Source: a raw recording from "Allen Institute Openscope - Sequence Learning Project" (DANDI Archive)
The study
Head-fixed mice on a running wheel passively watch three 2 s natural movie clips (A, B, C) while two-photon microscopy images four visual cortical areas at two depths each. Random-order sessions come before and after training on the fixed sequence A-B-C. The study asks whether cortical neurons come to predict a learned sequence, and whether this is common to several areas.

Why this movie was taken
It is one of many recordings, not chosen for what it shows. Awake female mouse 677038, 116 days old (Cux2-CreERT2;Camk2a-tTA;Ai93), had 3 earlier training sessions; this is 41 min into a random-order session. Lateromedial visual cortex (LM), 259 µm deep. GCaMP6f in upper-layer excitatory neurons brightens when a cell fires. Left: fluorescence. Right: dF/F against each pixel's median in this clip, black 0% to white +38%; flickering speckle is noise. Clips or grey screen change every 2 s, from 0.8 s; mean running speed is 0 to 5 cm/s, highest at about 6-12 s. 142 frames over 59.26 s, about 0.42 s apart, each averaging 4 raw frames, so brief events are blurred. 1.19 µm per pixel; motion-corrected, cropped, shrunk and smoothed; no bleaching correction.

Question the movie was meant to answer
Which cells, if any, change in brightness, when, and is there any relation to the clips, grey screen or running?

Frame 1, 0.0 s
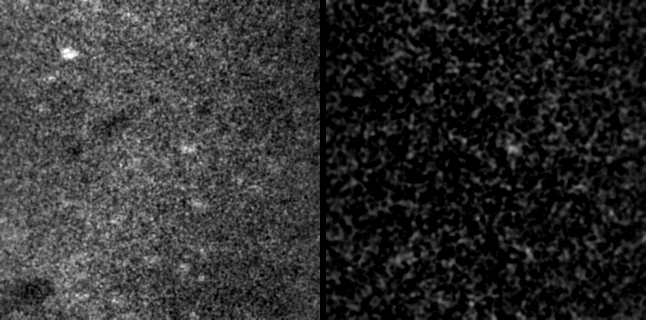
Excitatory neurons in the upper layers of LM, a higher visual area that receives input from primary visual cortex, are mostly quiet here, with one cell possibly active. Action potentials open voltage-gated calcium channels, and the calcium that enters binds GCaMP6f and brightens it. Each bright episode probably reports several spikes: in cells of this mouse line, imaged at a comparable field of view, only about 16% of single spikes and 24% of pairs were detectable [PMC8060029], so sparse firing can go unseen. Neurons of this type usually fire sparsely, each preferring particular image features or motion, and in mouse visual cortex running and arousal can also change their gain. The experiment asks whether some of them come to anticipate the trained order A-B-C, but a random-order stretch like this can mainly show responses to clips, grey screen or behavioural state.

A few compact bright spots, probably somata or thick processes, stand out from the dim neuropil. The brightest has no matching dF/F rise, so its brightness is probably a steady baseline, from high expression or resting calcium. A spot near the centre of the field does match a faint dF/F patch, suggesting modest activity above its median, though one noisy frame cannot settle this. The dark patches, the largest near one corner, are probably blood vessels, which lack GCaMP. Clip B is on screen, and clip A replaces it at 0.8 s.

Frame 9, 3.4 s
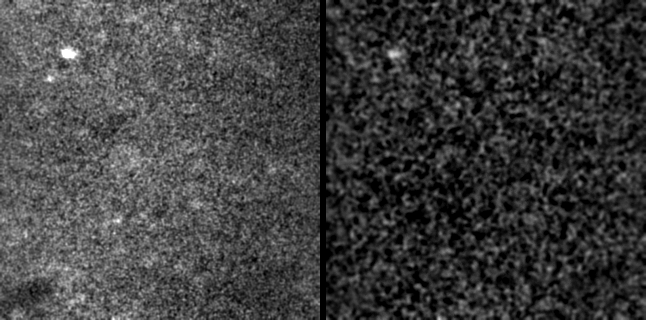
One excitatory neuron fires a strong, sustained burst while most neighbours stay near baseline. It is the steadily bright cell: its dF/F jumps by 0.4 s, stays near the top of the scale through 2.5 s, then declines at 2.9 and 3.4 s. It is still about 17% above its surroundings at 3.4 s, though a field-wide brightening then makes it look nearly gone. GCaMP6f decays within several hundred milliseconds, so a plateau of about two seconds probably needs repeated spiking, with the decline reflecting calcium clearance as firing slows. Thin extensions lighting up around it from 0.4 to 1.3 s are probably its proximal dendrites, filled with calcium by back-propagating spikes.

The cell near the centre brightens briefly at 0.4 s and is dark by 1.3 s, confirming the earlier hint of activity.

Both rises come about 1.6 s into clip B and precede the switch to clip A at 0.8 s, so that change cannot have started them; a late feature of B or ongoing activity could have. They also precede the fastest running.

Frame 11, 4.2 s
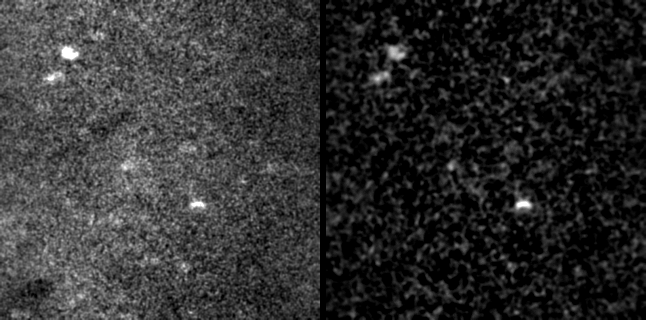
Four excitatory neurons are active within about 0.8 s, while most of the field stays near baseline. The cell that burst earlier is still raised and climbs slightly, from about 17% dF/F at 3.4 s to 21% at 3.8 s, so some renewed firing interrupts its decline. Its close neighbour shows at most a hint of dF/F at 3.8 s and a clear rise by 4.2 s. A third cell, just off the field centre and far from this pair, goes from no visible response at 3.8 s to the strongest dF/F in view at 4.2 s, which probably reflects a rapid burst of spikes. Its crescent outline may be cytoplasm beside a dark nucleus, from which GCaMP6f is usually excluded. A neuron left of centre rises more weakly at the same time.

These rises come about 1.0 to 1.4 s after clip B began at 2.8 s, late for an onset response. A feature within the clip could drive them, as could shared input or arousal; one coincidence cannot decide. The fastest running has not begun.

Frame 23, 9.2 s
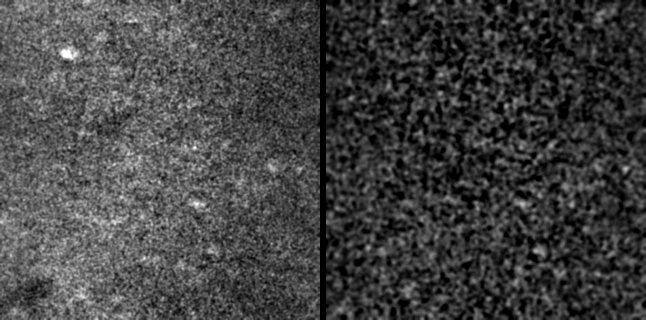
Activity passes between small sets of LM neurons rather than rising across the field, and the sets become larger than before. The off-centre cell weakens by 5.0 s, fires again strongly by 5.9 s, stays high through 7.6 s and then fades, so it probably received renewed drive rather than one long burst. The pair's second cell and a left-of-centre neuron fire at 5.5 and 5.9 s, 0.7 to 1.1 s into clip C, and the central cell peaks at 6.3 s. Cells near the top edge follow at 6.7 s, then one toward the right peaks at 7.1 s. One neuron below the centre leads at 8.0 s, four are active there at 8.4 s, and by 9.2 s they have mostly faded, consistent with brief firing and calcium clearance.

The 5.5 to 6.3 s firing could follow features of clip C. The later group cannot be following a clip, because a grey screen has been on since 6.8 s; a delayed response to the clip's end, ongoing activity or the running that is now at its fastest could drive it. The off-centre cell's rebound begins before the fastest running, and the lull at 9.2 s falls within it, so running alone does not explain the activity.

The first bursting cell remains bright without clearly elevated dF/F from about 5.5 s, so it has a high baseline, with bursts on top.

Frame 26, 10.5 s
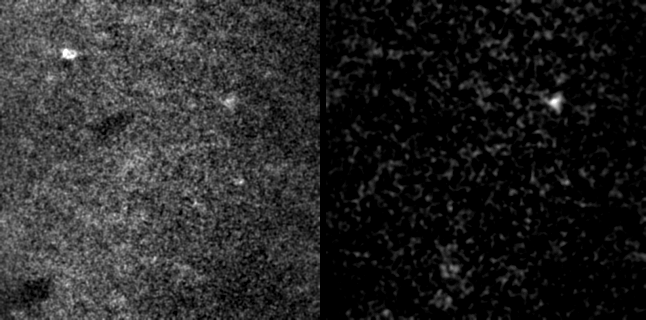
Firing passes through several separate LM neurons within about a second, continuing the sparse turnover. A neuron right of centre goes from no visible response at 9.2 s to a very strong dF/F rise at 9.7 s, which points to a rapid burst of spikes. It is still strong at 10.1 s and only faint at 10.5 s, roughly in line with GCaMP6f decay once firing stops. A second cell, left and below centre, is active at 9.7 and 10.1 s and gone at 10.5 s, just as a third, in the upper right, lights up.

Clip B began at 8.8 s. The first rise comes about 0.9 s later and the third about 1.7 s later, before the 10.8 s change, so neither fits a simple onset response. Features within the clip could drive them. All fall during the fastest running, but so few cells respond that arousal alone is an unlikely cause.

Across the field the background drops at 10.5 s, and the inside of the dark corner vessel, which has no GCaMP, drops by nearly as much. Less stray screen light is therefore the likely cause. Against the local surroundings, both fades remain real.

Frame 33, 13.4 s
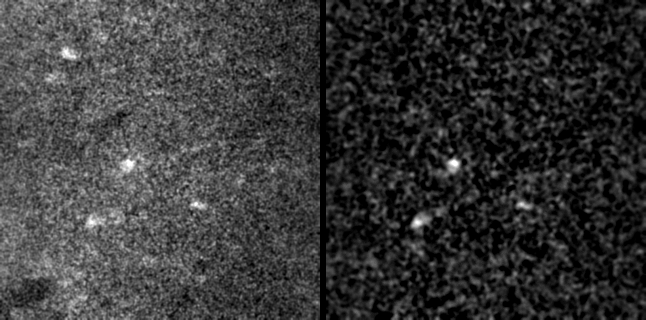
Firing keeps moving between a few LM neurons, and some of it now recurs with the same clip. As the upper-right neuron fades at 10.9 s, one nearer the top edge and one below and right of centre brighten, just after clip C starts at 10.8 s. Both stay high at 11.3 s; by 11.8 s the lower one is gone and the upper one weaker. Neither fires when clip C starts again at 12.8 s, so an onset response is not supported.

The neuron just left of centre starts to rise at 11.3 s and fires strongly at 11.8 s, 1.0 s into clip C, has lost its signal by 12.6 s, and fires again at 13.4 s, 0.6 s into the next clip C. It also fired 0.7 to 1.1 s into clip C at 5.5 to 5.9 s. Three bursts in the same part of one clip suggest that a feature there drives it. The off-centre cell is weakly active at 11.8 and 13.4 s too. A lower-left neuron is faint before the 12.8 s change and stronger after it. Firing continues as the fastest running ends, so it does not depend on it.

The whole field dims again at 12.6 s, late in the clip. The vessel interior dims with it, so stray screen light is the likely cause.

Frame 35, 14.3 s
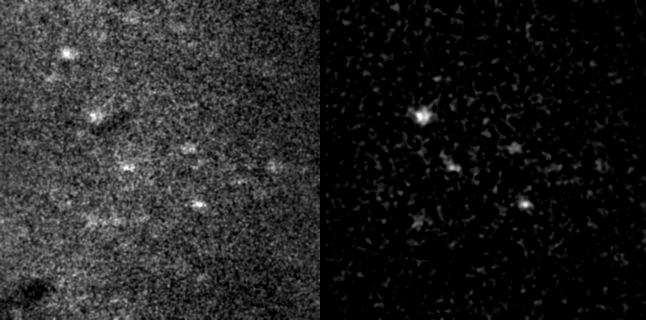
Firing is handed from one small set of LM neurons to another in the middle of clip C. The left-of-centre neuron's burst lasts through 13.9 s, then drops sharply by 14.3 s, and the lower-left neuron fades from 13.4 s on, both compatible with slower spiking and calcium clearance. Meanwhile the off-centre neuron, below and right of centre, faint at 13.4 s, is strongest at 13.9 s and still active at 14.3 s. Another, beside a dark, probably vascular strip, is weak at 13.9 s and becomes the strongest in view at 14.3 s, with the cell near the centre rising faintly.

These staggered rises, about 0.6 to 1.5 s after clip C started at 12.8 s, could follow successive features of the clip. In the clip C at 4.8 s the left-of-centre cell, the off-centre cell and the central cell also fired at 0.7 to 1.5 s, the central cell last, which supports this, although the strip-side neuron did not join them then. The fastest running is over.

Background dF/F falls at 13.9 s and stays low, and the vessel interior falls as well, so stray screen light is the likely cause. The rises occur despite it.

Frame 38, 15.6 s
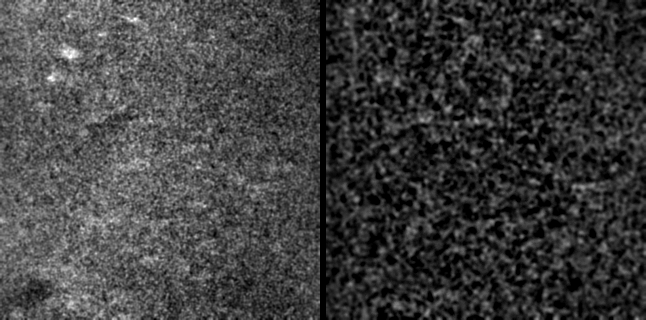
The active set of LM neurons falls silent around the switch from clip C to clip B at 14.8 s, and no new strong burst replaces it. The neuron beside the vessel-like strip, strongest at 14.3 s, loses much of its dF/F by 14.7 s and declines further through 15.6 s, which fits slower spiking and GCaMP6f calcium clearance. The other cells active at 14.3 s are nearly gone by 14.7 s. A neuron near the right side rises briefly at 14.7 s, just before the change, so that change cannot have started it, and it is nearly gone at 15.1 s.

Diffuse dF/F rises across the field between 14.7 and 15.1 s and rises further at 15.6 s. The interior of the corner vessel brightens by at least as much as the tissue, so stray light from the brighter clip is the likely cause rather than neuropil activity. The raised background makes weak responses harder to see. One is probably present at 15.6 s: the steadily bright cell's neighbour stands about 9% above its surroundings.

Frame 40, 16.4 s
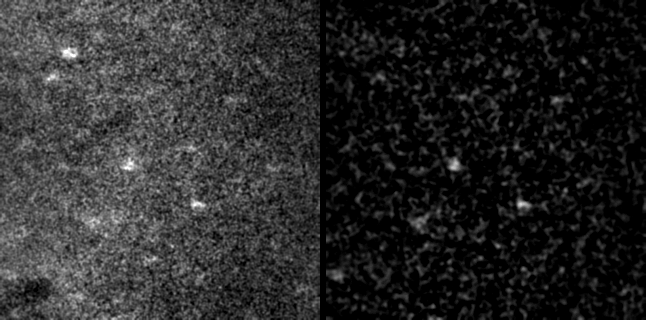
A small set of LM neurons starts firing together late in clip B, ending the lull that began around the 14.8 s change. Two neurons, the one left of centre and the off-centre one below and right of centre, have no clear dF/F response at 15.6 or 16.0 s but stand out strongly by 16.4 s, so each probably fired a burst within about 0.4 s. A lower-left neuron, the steadily bright cell's neighbour and one in the upper right rise more weakly.

The two strong cells also fired around 13.4 to 13.9 s, about 0.6 to 1.1 s into clip C. They now rise 1.6 s into clip B, and both, with the bright cell's neighbour, rose 1.4 s into the clip B that began at 2.8 s. A late feature of B therefore probably recruits them, although neither fired late in the clip B at 8.8 s, so the response is not reliable. The fastest running is over.

Background dF/F drops at 16.4 s, 0.4 s before the next change, as it did late in the previous B. Vessel and tissue dim together, so less stray screen light is the likely cause, and these cells brighten against the trend.

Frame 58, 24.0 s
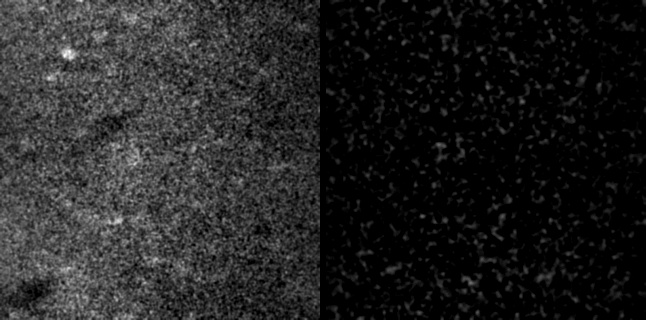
LM neurons keep firing in small, changing sets, a different set joins during clip A, and the left-of-centre neuron gives the strongest burst of the interval. By 17.7 s the two neurons strongest at 16.4 s are quiet. Two others are active 0.9 s into clip A, one left of and below centre and one at the bottom edge; the latter fires most strongly at 18.5 s, where its ring shape fits GCaMP6f filling cytoplasm around a dark nucleus. A neuron near the right side flashes at 18.1 s. During the next clip A, a neuron on the left is active from 19.3 s and the one left of and below centre fires again at 19.8 s, 1.0 s in. It rises faintly at 23.5 s too, 0.7 s into a third clip A, so it may prefer a feature of A.

The left-of-centre neuron rises alone and very strongly at 22.3 s, is still strong at 22.7 s and is silent by 23.5 s, enough time for calcium clearance. Its burst starts 1.5 s into clip B, before the 22.8 s change, matching its late-B firing at 4.2 and 16.4 s. It had not fired in either of the two preceding A clips. It came long after the fastest running, so it did not need it.

At 21.4 s the whole field brightens, vessel interior included, so stray screen light is the likely cause.

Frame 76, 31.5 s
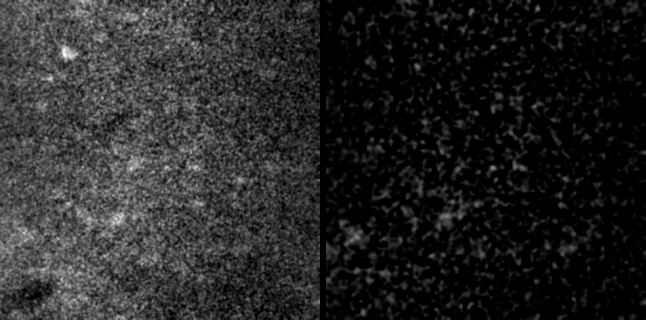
LM neurons fire very little for most of this interval, the quietest of the recording so far, and no moment matches the strong burst at 22.3 to 22.7 s. Possible small rises at 25.2 s, at the left edge, above the centre and toward the lower right, barely exceed the noise. Two grey screens follow, from 26.8 to 30.8 s, and during them no strong burst occurs; one neuron below and right of centre is weakly active at 29.0 s and the steadily bright cell's neighbour at 29.8 s. The mouse is still, so this contrasts with the active group in the grey screen at 8.0 to 8.4 s, which coincided with the fastest running. Running, arousal or the preceding clip could account for the difference.

At 31.5 s, about 0.7 s after clip A returns at 30.8 s, one patch in the lower left and the neuron left of and below centre rise together. That neuron fired 0.7 to 1.0 s into three earlier A clips, so a feature of A may drive it again.

The field dims at 26.5 s near the end of clip A, whereas it stays nearly constant through both grey screens. That fits stray light following the brightness of the screen.

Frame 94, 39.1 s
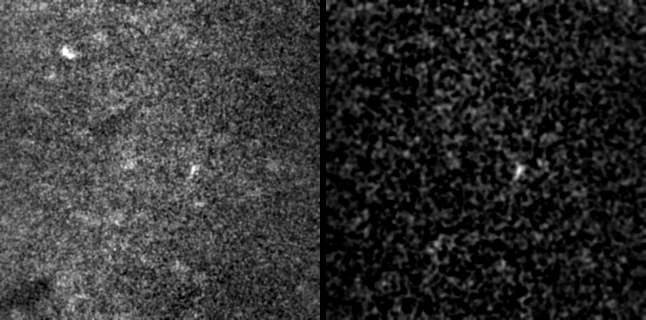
LM neurons continue their sparse firing: clip A again engages one neuron, and clip C then brings back the left-of-centre cell with a burst as strong as any so far. The neuron left of and below centre strengthens to 31.9 s, 1.1 s into clip A, while a neuron on the left is active at 31.9 and 32.4 s. It fires again at 33.6 s, 0.8 s into the next clip A, so it has now responded in five of the last six A clips. A cell roughly 50 µm from the steadily bright neuron, and distinct from its close neighbour, is weakly active at 33.2 s and stronger at 34.9 and 35.3 s, as a grey screen begins.

At 37.4 s, 0.6 s into clip C, the left-of-centre neuron starts firing; it saturates dF/F at 37.8 s, with a weaker cell near the upper-right corner, and fades gradually through 39.1 s, slowly enough that some firing probably continued. It fired at the same point of clip C at 5.5, 11.8 and 13.4 s and did not fire in the A clips or grey screens between, so tuning to a feature of C is likely.

At 39.1 s an elongated soma or process just right of centre brightens, 0.3 s after a second clip C starts at 38.8 s; onset drive is possible but unproven. Background changes are shared with the vessel-like corner, so stray light is the likely cause.

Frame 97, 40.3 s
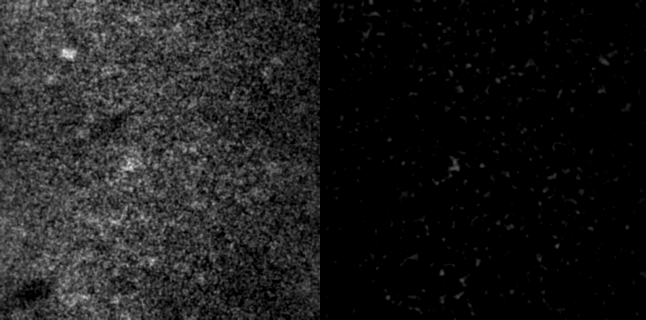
The LM neuron left of centre fires another brief, strong burst while nearly all its neighbours stay near baseline. It has no clear dF/F response at 39.5 s, rises strongly at 39.9 s and leaves only a faint trace at 40.3 s, so it probably fired for a few hundred milliseconds before calcium cleared. This burst comes about 1.1 s into clip C, close to the 1.0 s at which the preceding burst peaked, and that was clip C as well. All five times it has fired in clip C, its signal has been strong at 0.6 to 1.1 s, which favours a feature in that part of the clip over ongoing input. In other work, visual cortical neurons answer natural movies in brief episodes that are precise in time but vary from trial to trial [PMC8397750].

The elongated soma or process right of centre is already gone by 39.5 s, so its signal was short-lived.

Background falls at 39.9 s and again at 40.3 s, before the next change. The vessel-like corner darkens by as much as the tissue, so less stray light is the likely cause. The dimming cannot explain the burst's rise.

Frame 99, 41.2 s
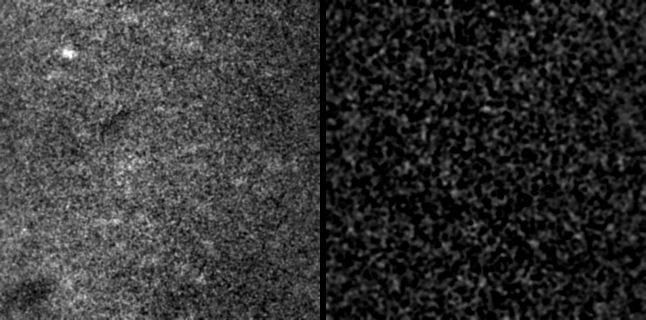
One LM neuron in the lower left, beside the vessel-like dark corner, fires briefly around the switch to clip B at 40.8 s, and then no burst stands out. It shows no clear dF/F response at 40.3 s, rises in both fluorescence and dF/F at 40.8 s and is indistinct by 41.2 s, which fits a few spikes followed by calcium clearance. Weaker patches nearby at 40.8 s could be its dendrites or dimmer neighbours. Averaging blurs whether the firing began before or after the change, so this is not evidence of an onset response. The left-of-centre neuron's residual signal is gone by 40.8 s, so its burst has ended.

Diffuse dF/F rises modestly at 40.8 s, then across the whole field at 41.2 s, including the vessel-like corner. The same rise came early in clip B at 15.1 and 21.4 s, and the vessel interior follows it closely, so stray light from this clip is the likely cause rather than visually driven neuropil activity. It may hide weak responses.

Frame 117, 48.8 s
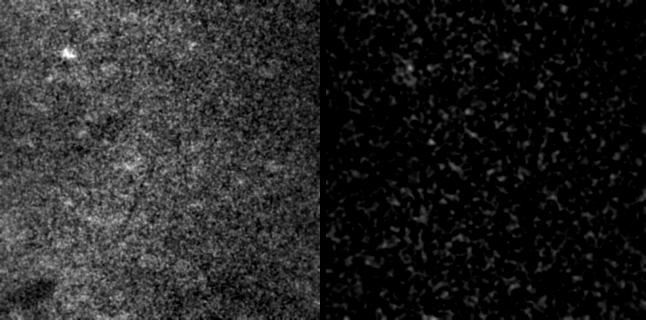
LM neurons keep firing sparsely, a few at a time, with bursts during clips and silence in the grey screen. At 42.4 s the left-of-centre repeat participant is active again, its ring shape fitting calcium-filled cytoplasm around a dark nucleus. This is 1.6 s into clip B, as at 16.4 s and close to the 1.4 and 1.5 s of 4.2 and 22.3 s, so it appears to have two preferred moments, late in B and about 0.6 to 1.1 s into C. A neuron at the top edge is active at 43.3 and 43.7 s, early in a second clip B. The off-centre cell and two lower-left neurons rise at 44.1 s, 1.3 s into that clip, and the off-centre cell is strongest at 44.6 s; it too fired late in B at 4.2 and 16.4 s. The repeat participant stays silent this time.

No burst is detected during the grey screen from 44.8 to 46.8 s. At 47.1 s, 0.3 s into clip C, a neuron left of and below centre fires strongly and fades by 47.9 s, with a diffuse patch near the steadily bright neuron at 47.5 s. The repeat participant misses this clip C. A faint ring persists near that patch at 48.8 s, perhaps a weakly firing soma.

Diffuse dF/F is higher early in both B clips and in C, when stray screen light could hide weak responses.

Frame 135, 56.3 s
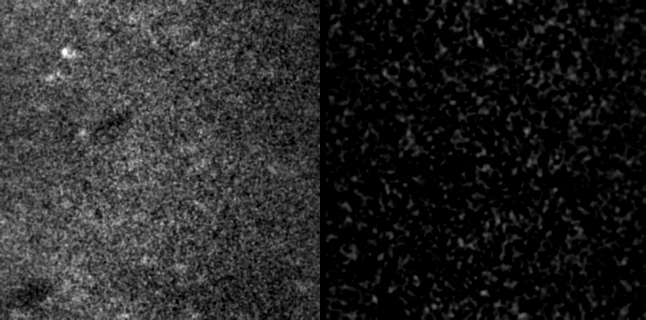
LM neurons hand firing through a small group centred on a cell beside the vessel-like strip, then fall nearly silent again. The neuron left of and below centre flickers at 49.2 s, 0.4 s into clip A, and the faint ring near the steadily bright neuron is gone by 50.0 s. The strip-side cell starts at 50.4 s, still 0.4 s before the change to clip C, so that change cannot have started it. It saturates at 50.9 s, when a patch near the bright neuron joins, and the neuron left of and below centre rises at 51.3 s. The strip-side cell fades by 51.7 s and fires again at 52.1 s. It lies some 24 µm from the strip-side cell of 14.3 s, so the two are separate neurons.

At 52.5 s a neuron right of centre fires strongly, 1.7 s into clip C; its position matches the cell that burst at 9.7 s, then in clip B. Features within the clip or ongoing input could drive this handover, without fast running. The left-of-centre repeat participant stays silent through both clip C presentations at 50.8 and 52.8 s, so its response to C is not reliable.

No burst stands out at 53.8 s. One small spot near the bottom edge brightens at 54.6 s, before the grey screen at 54.8 s, and is gone by 55.5 s.

The field-wide rise at 51.3 s and drop by 52.5 s follow the screen, with the vessel changing too.

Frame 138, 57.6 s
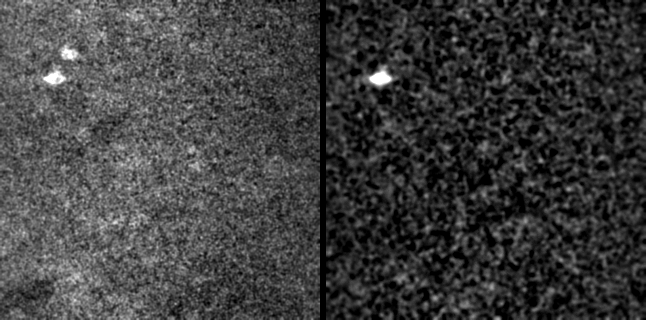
One LM neuron fires a strong, isolated burst after a near-silent spell. The close neighbour of the steadily bright cell has only its dim baseline fluorescence and no clear dF/F response through 57.2 s, then saturates dF/F by 57.6 s, so it probably fired a rapid series of spikes within about 0.4 s. It is the earlier partner that rose at 4.2 s. The steadily bright cell shows no matching dF/F rise, so the two neurons do not always fire together.

The burst is seen 0.8 s after clip B begins at 56.8 s. A weak rise of this neuron came at the same point of clip B at 15.6 s, but it rose later, at 1.4 s, in the clip B at 2.8 s, and also fired in clip C, so a clip feature, a slow onset response and ongoing activity all remain possible. The fastest running ended long before. A small spot at the bottom edge brightens at 57.2 s and is gone by 57.6 s, possibly a brief response of another cell.

Diffuse dF/F climbs early in clip B, and the vessel interior climbs with it, so stray screen light is the likely cause. It does not explain so local a burst.

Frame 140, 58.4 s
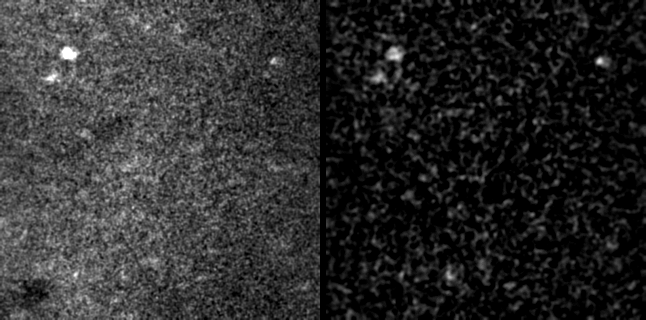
The burst in the steadily bright cell's neighbour winds down, and other LM neurons take over late in clip B. The neighbour's dF/F falls from saturation at 57.6 s to a crescent at 58.0 s and a weak patch at 58.4 s, a decline over about 0.8 s that fits slowed spiking and GCaMP6f calcium clearance. The crescent probably marks cytoplasm beside a dark nucleus.

The steadily bright neuron shows at most a slight rise at 58.0 s but brightens moderately by 58.4 s, so the two neurons are active in succession here. Local excitation or a later clip feature could explain that order; a focal shift is less likely, because the neighbour fades as this cell brightens. An upper-right neuron, faint at 58.0 s, is clear at 58.4 s, with a weaker spot near the bottom edge.

These rises come 1.6 s after clip B began at 56.8 s and without fast running, so neither an immediate onset response nor running explains them. The bright neuron's first burst also began about 1.6 s into clip B, at 0.4 s. The left-of-centre repeat participant does not fire in this B. Background dF/F drops at 58.4 s, most likely from less stray light, yet these cells brighten against it.

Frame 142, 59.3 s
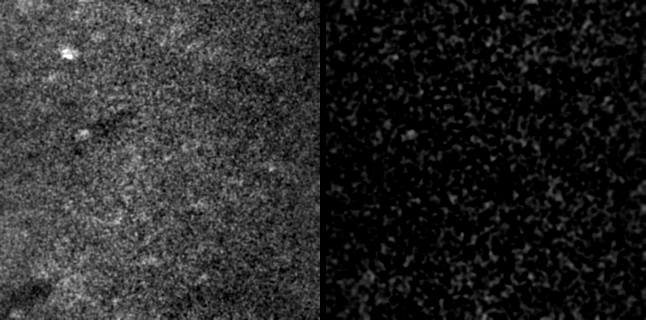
The small active group of LM neurons falls quiet as clip B gives way to grey screen at 58.8 s, and only one weak candidate follows. The steadily bright neuron, its neighbour and the upper-right cell all lose their clear dF/F by 58.8 s, while the bright neuron keeps its high baseline fluorescence. Slower spiking and calcium clearance fit. The background dims further in vessel and tissue alike, from less stray light, but the cells fall relative to their surroundings too.

By 59.3 s a cell beside that strip, at the position of the one active at 50.4 to 52.1 s, shows a faint dF/F rise, 0.4 s after the change. It may be a weak response to the clip's end or spontaneous firing.

Over the minute, firing stayed sparse. The left-of-centre neuron fired in five of eight C clips and four of seven B clips that began in view, each at its own point in the clip, with no burst starting in the eight A clips and none in the six grey screens before this one. Another neuron fired mainly in A. Most cells fired too seldom to test. Strong bursts did not need running, although several cells were active together most often while the mouse ran.

